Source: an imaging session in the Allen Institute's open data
# After the picture vanishes: offset, pause and rebound in the visual cortex of a resting mouse

This mouse was supposed to report changes in a stream of flashed pictures. She reported 4 of 319 and sat still for most of the hour. Her primary visual cortex (V1) kept a precise schedule all the same. When a repeated picture disappeared, the population fired, fell quiet, and fired again about a third of a second after the picture had gone.

The phases of this cycle behave like different processes. They favour different depths, they change in different directions when a picture repeats, and a fidget or a drop of water strengthens or weakens them selectively. Of two sheets of neurons only 39 µm apart, one favours the offset and the other the rebound.

## The circuit and the experiment

In the textbook account, signals from the visual thalamus arrive mainly in layer 4 of V1, pass up to layers 2 and 3, and go down to layer 5, which also receives some thalamic input directly. Inhibitory neurons shape every step, and arousal changes both the thalamus and the cortex.

Here two-photon imaging followed 3,307 neurons in a column of V1 400 µm wide, at eight depths from 31 to 303 µm. The six-month-old female expressed a fast calcium indicator, jGCaMP8s, concentrated in cell bodies. Excitatory and inhibitory neurons both carried it and cannot be told apart, though most will be excitatory. Activity is given as the percentage change in fluorescence (ΔF/F). A cell's signal fell by half in under 0.2 s, and thousands of flashes sampled at slightly different moments resolve its average time course to a few tens of milliseconds.

The session belongs to the training stage in which the task uses natural images. One of eight images appeared for 250 ms, followed by 500 ms of grey. It was typically shown about 12 times before another replaced it, and a prompt lick after the change earned water. Five further changes at the start, and one after every ten misses in a row, came with a free drop. Five minutes of grey screen came before and after the 4,801 flashes, and a 30 s film, shown ten times, ended the session.

The mouse answered changes no more often than control flashes with no change (1 of 42), but she did not ignore water. She licked after 34 of 35 free drops, with a median delay of 1.4 s. She rocked the wheel in short bouts and almost never ran. This is therefore a cortex in an animal that could be roused but was not doing the task.

## 1. Activity peaks twice after a repeated image has gone

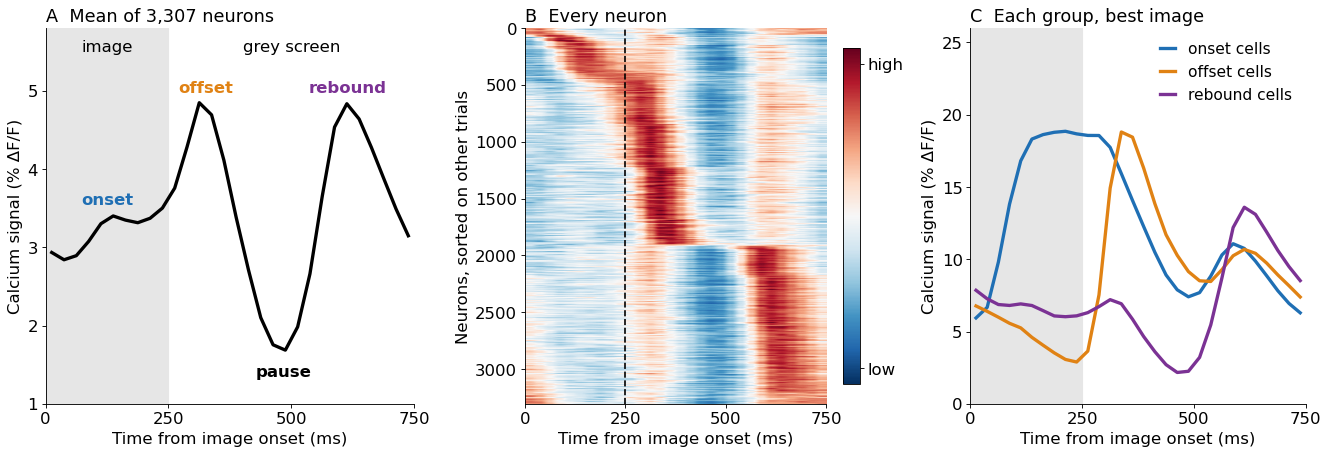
During a repeated image, mean activity rose only from 2.8% to 3.4% ΔF/F (panel A), partly because it rode on the tail of the previous cycle. It climbed to 4.8% about 70 ms after the image vanished, fell to 1.7% at about 240 ms, and returned to 4.8% at about 360 ms, with nothing on the screen. I call these phases onset, offset, pause and rebound. In the pause, activity fell to or below its level on a steady grey screen, and the rebound overshot that level.

The late peaks reflect cells firing together. Allowing for the decay of calcium, average activity over the whole grey interval was no higher than during the image. The peaks also dominate only for repeats: a newly changed image drove the population to nearly 7% before it vanished.

Averaged over the eight images, only 16% of neurons peaked during a repeat or just as it ended. Another 41% peaked around the offset volley and 41% in the rebound (panel B). The offset peak contains both true offset responses and the late climax of slowly rising responses to the image.

Counting a reliable rise of more than 5% ΔF/F to at least one image, 37% of neurons were onset cells (55% if changed images are included), 22% offset cells and 37% rebound cells, with overlap between the groups. Scrambled flash times gave under 0.3%. Individual onset responses were strong (panel C), but an onset cell answered on average two of the eight images, whereas a rebound cell followed 3.5. A rebound of some size was detectable in 72% of all neurons.

The rebound was two to three times larger in cell bodies than in the surrounding mesh of fibres, and survived subtraction of that background. Stray light from the screen changed only when the image came and went, so it cannot produce a peak in the middle of the grey.

Other work describes stimulus-evoked oscillations of 3–5 Hz in mouse V1 (Einstein et al., 2017), which have been tied to the loop between thalamus and cortex (Nestvogel and McCormick, 2022) and to stimulus familiarity (Gao et al., 2021). The 290 ms between offset and rebound corresponds to about 3.4 Hz. The rebound may be one beat of such a rhythm, with cells firing together as inhibition lifts. Its trigger is uncertain: larger offset volleys were not followed by larger rebounds, and with one flash duration it could be timed from either edge of the image. Anticipation of the next flash cannot be excluded, since no flash was ever omitted. But the rebound was already declining before the next image arrived, and in the still mouse it did not grow over the hour.

## 2. Two sheets of cells 39 µm apart favour different phases

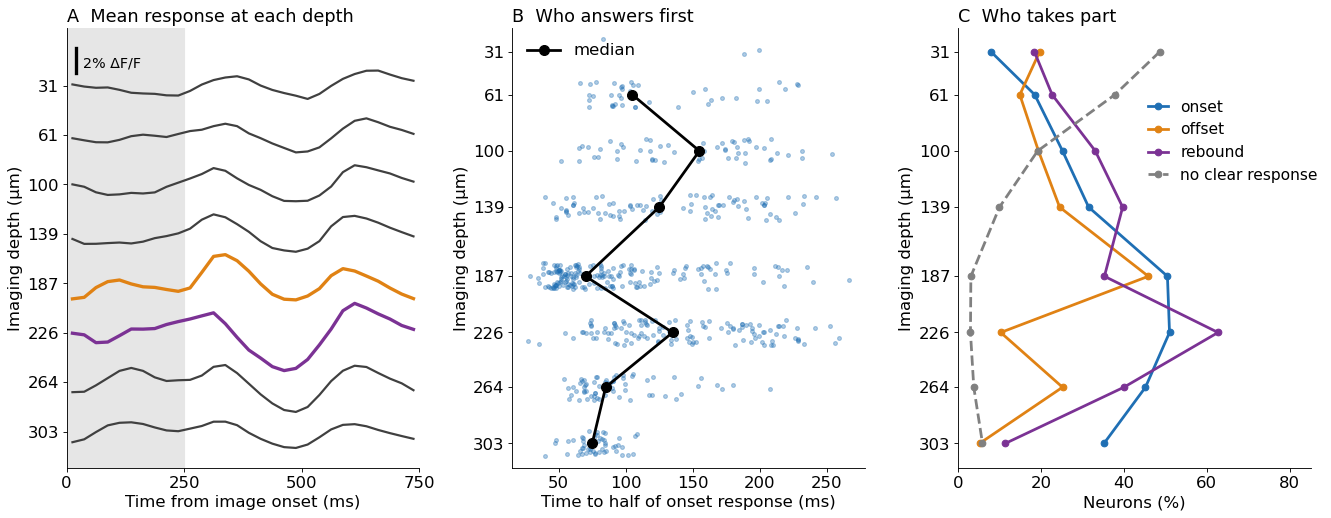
Neurons at 187 µm and in the deepest planes answered first (panel B). Among strongly driven cells, the median time to half of the onset response was 70 ms at 187 µm, against 125 ms in the planes above and 135 ms at 226 µm. The two deepest planes were fast again, at 85 and 75 ms. Each cell kept its place in this order across separate halves of the trials (rank correlation 0.92). The pattern also held among cells of similar response size and on the first flash after a change.

The fast sheet at 187 µm also marked the image's disappearance. There, 46% of neurons were offset cells, against 10% at 226 µm, and the gap appeared for all eight images. The rebound ran the other way, recruiting 35% at 187 µm and 63% at 226 µm (panel C). Both planes had the same share of onset cells, about half, and similar signal quality. Cells at the same position in simultaneously scanned planes did not share these responses, which argues against optical leakage.

The phases also differed in precision. Among strong responders, the middle half of onset times spanned 90 ms. The middle half of offset times spanned only 15 ms, centred 55 ms after the image vanished, and that of rebound times 25 ms. The image builds its pattern gradually, but its removal strikes the responding cells almost at once.

Short latency and brisk responses to both edges of a flash are what direct thalamic input should produce. Cell bodies were equally small and crowded from 100 to 226 µm and larger and sparser in the deepest planes, about 11 µm across against 12–13 µm. My guess, mainly from timing, is that 187 µm is layer 4, that 226 µm lies near its border with upper layer 5 and is driven more by cortical connections, and that the deepest cells receive thalamic input of their own. These depths are unusually shallow for those layers, and no histology confirms the assignment. The alternation of fast and slow sheets does not depend on it.

## 3. The sharp rebound belongs to stillness

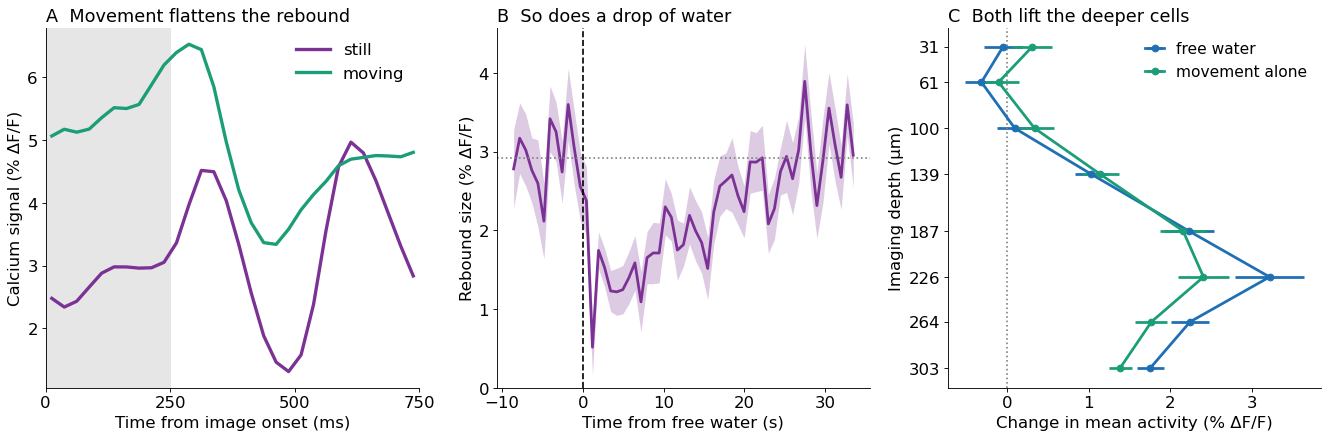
With the mouse still, the population rose by 3.5% ΔF/F from pause to rebound, and it rose on 90% of individual flashes. When she moved the wheel, the rise was 1.2% (panel A). Movement mainly filled in the pause and raised the rest of the cycle, leaving the level at the time of the rebound about the same. A sharp burst became a gentle recovery. Because the burst is largest when the animal is motionless, body movement is an unlikely source of it.

Movement did not simply turn everything up or down. It increased the responses of onset cells by 48%, while reducing those of offset cells by 30%. The rise of rebound cells shrank by 59%, although the level they reached fell by only a fifth. The moving cortex thus gave more weight to the image and less to its aftermath.

A free drop of water had a similar effect (panel B). Over the next six seconds the rebound shrank from 2.9% to 1.3%, falling after 27 of the 30 drops that followed the opening warm-up. It needed about 20 s to recover. Licking was usually over within five seconds, but fidgeting lasted about as long as the recovery and accounts for part of the effect. Even on still flashes 6–15 s after a drop, the rebound was a third smaller than usual.

Stillness alone did not produce the rhythm. Shared fluctuations at 2.5–4 Hz, over and above the average flash response, had about six times more power during flashes than on steady grey, with the mouse still in both. Slower fluctuations grew two- to threefold. The flashes may ring a resting circuit, though responses that vary from flash to flash would also add such power.

Arousal is known to shift the membrane potential of visual thalamic neurons (Molnár et al., 2021), and a steadier drive from the thalamus could fill the pause and prevent the burst. That is a plausible mechanism only. The thalamus was not recorded, and related oscillations have been reported in aroused and moving mice too (discussed by Gao et al., 2021).

## 4. The rebound depends on the image but only weakly echoes it

A general network burst might be expected to forget its trigger. This one did not. In 54% of rebound cells, the size of the rebound depended on which image had just been shown. On separate trials, rebound cells rose by 11.3% after their best image and 6.5% after the others. The pattern of rises across the population identified the preceding image on 73% of held-out flashes in the still mouse, where chance is 12.5%.

Fading calcium from earlier responses could contribute to that score. However, 315 rebound cells had no clear onset or offset response, and they were about as selective, rising by 10.8% against 6.2%.

The preferences overlapped only partly with those at onset. About 650 neurons responded both to a newly changed image and in the rebound. Allowing for their fading onset signal, which masks a later rise, the same image was best for both in 20–25%. That is nearly twice chance, but well short of the 50% agreement between rebounds on separate trials. Onset cells rebounded roughly 40% more strongly after their preferred image than after the others.

Late, stimulus-selective responses are known in mouse V1 after brief grating flashes, where they were described as a reactivation lasting about 2 s (Funayama et al., 2015). The rebound here is much briefer. Cells with large rebounds tended to be those that followed the population's spontaneous fluctuations on the grey screen (rank correlation 0.49, or 0.32 allowing for signal size and noise). I suspect that the rebound recruits a standing group of tightly coupled cells, and that the last image biases which of them fire.

## 5. Repetition weakens the onset and strengthens the offset

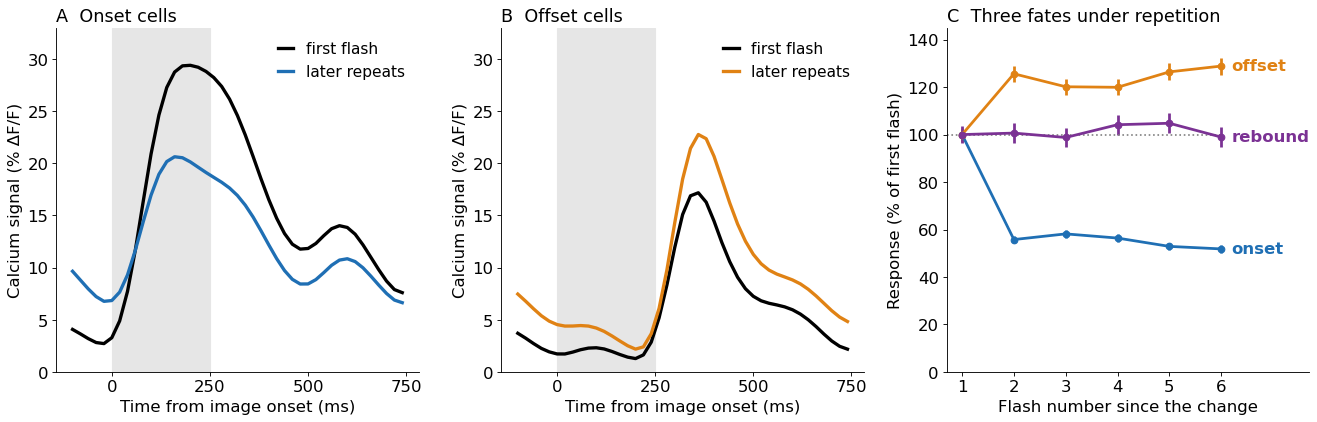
Onset cells adapted almost in a single step. In cells chosen on separate trials, the second flash of an image evoked 56% of the first response, and later repeats 50%. Some of this drop reflects activity left over from the previous cycle. Measured from a common baseline, repeats evoked 68%.

Offset cells did the opposite. Their response grew by 26% on the second flash and was 28% larger on later repeats (95% interval 21–36%), or 10% larger in cells picked for their first-flash response alone. The growth persisted when the mouse stayed still, and it cannot be leftover calcium, because the cells started from nearly the same level just before the image vanished (panel B). The rebound did not change, staying at 101% of its first value.

A changed image therefore tips the balance from offset cells towards onset cells for one flash. This signal was plain even though the animal did nothing with it. Activity during the image identified all 315 missed images in held-out tests, and it distinguished a change from the preceding repeat with 90% accuracy. The information was in V1, and she did not use it, perhaps through low motivation or incomplete learning.

Depression of recently used synapses has been proposed as the memory that supports this task (Hu et al., 2021), and it fits the onset cells. It does not by itself explain the growing offset response. One guess is that the large first response recruits inhibition that holds offset cells down, so that they are released once the onset cells adapt.

## 6. Water acts like movement, and mostly on deeper cells

In the five seconds after a free drop, 25% of neurons became more active and 6% less active. Unrewarded image changes did nothing comparable over that period. The balance shifted steeply with depth. In the top three planes, 9% of cells were excited and 11% suppressed. In the deepest two, 48% were excited and 2% suppressed.

This could pass for a reward signal, but 33 spontaneous bouts of wheel movement, without water or licking, produced a similar depth profile (panel C of the figure on stillness). Across neurons the two effects correlated at 0.81, about as well as either agreed with itself across halves of the trials. Of the cells affected by water, 97% shifted in the same direction with movement. The effect survived background subtraction, and the suppressed cells dimmed while the tissue around them brightened.

Water lifted the deepest three planes somewhat more than movement did, so reward or licking may add something. The likely main cause is a shared movement or arousal input that excites deeper neurons and brings a balance of excitation and inhibition to the upper ones.

## 7. Few cells are persistently suppressed, and the unresponsive ones lie near the surface

Brief suppression in the pause was widespread, but lasting suppression was rare. Only 66 neurons (2%) were less active during flashes than on grey at both the start and the end of the task, comparing still periods. A different treatment of the baseline raised the suppressed share to about 5%.

Of the 66, 52 lay at 187 µm or deeper. Their activity fell from about 10% ΔF/F on grey to 2–3% during flashes. When the flashes ended, it surged to 20% over the next 15 s with the wheel still, then settled near 8%. This single event could be release from prolonged inhibition, or arousal, since movement also excited these cells. They were visual: 94% followed the film reliably.

Indeed, eight pictures understate how much of V1 responds. Some 36% of neurons had no clear onset or offset response, even to a changed image, yet 63% of those followed the film. Overall, 74% of neurons did so.

That left 12% with no clear response to the images, in the rebound or to the film. They made up 40% of the top two planes and under 4% from 187 µm down. Many had weak signals and may be poorly measured, and 42% still showed a faint rebound. But the depth difference persisted among clearly active cells: 14% in the top three planes against under 1% from 187 µm down. Upper-layer neurons may be more selective, waiting for features that were never shown.

## What this session can and cannot say

These results come from one column in one mouse on one day. They cannot show whether the rebound is a product of training, of familiarity, or of any flashed image in a resting animal. Wheel movement stood in for arousal, and pupil size and eye movements were not available. Stray screen light also hints that the images were slightly darker than the grey, so offset cells may partly be answering a brightening. Calcium shows when cells were active, and the inhibition invoked above remains an inference.

What the session does show is that the grey interval is no neutral baseline. In this resting animal it held the two highest calcium peaks that a repeated image evoked, carried information about that image, and was reshaped for about 20 s after a single drop of water.

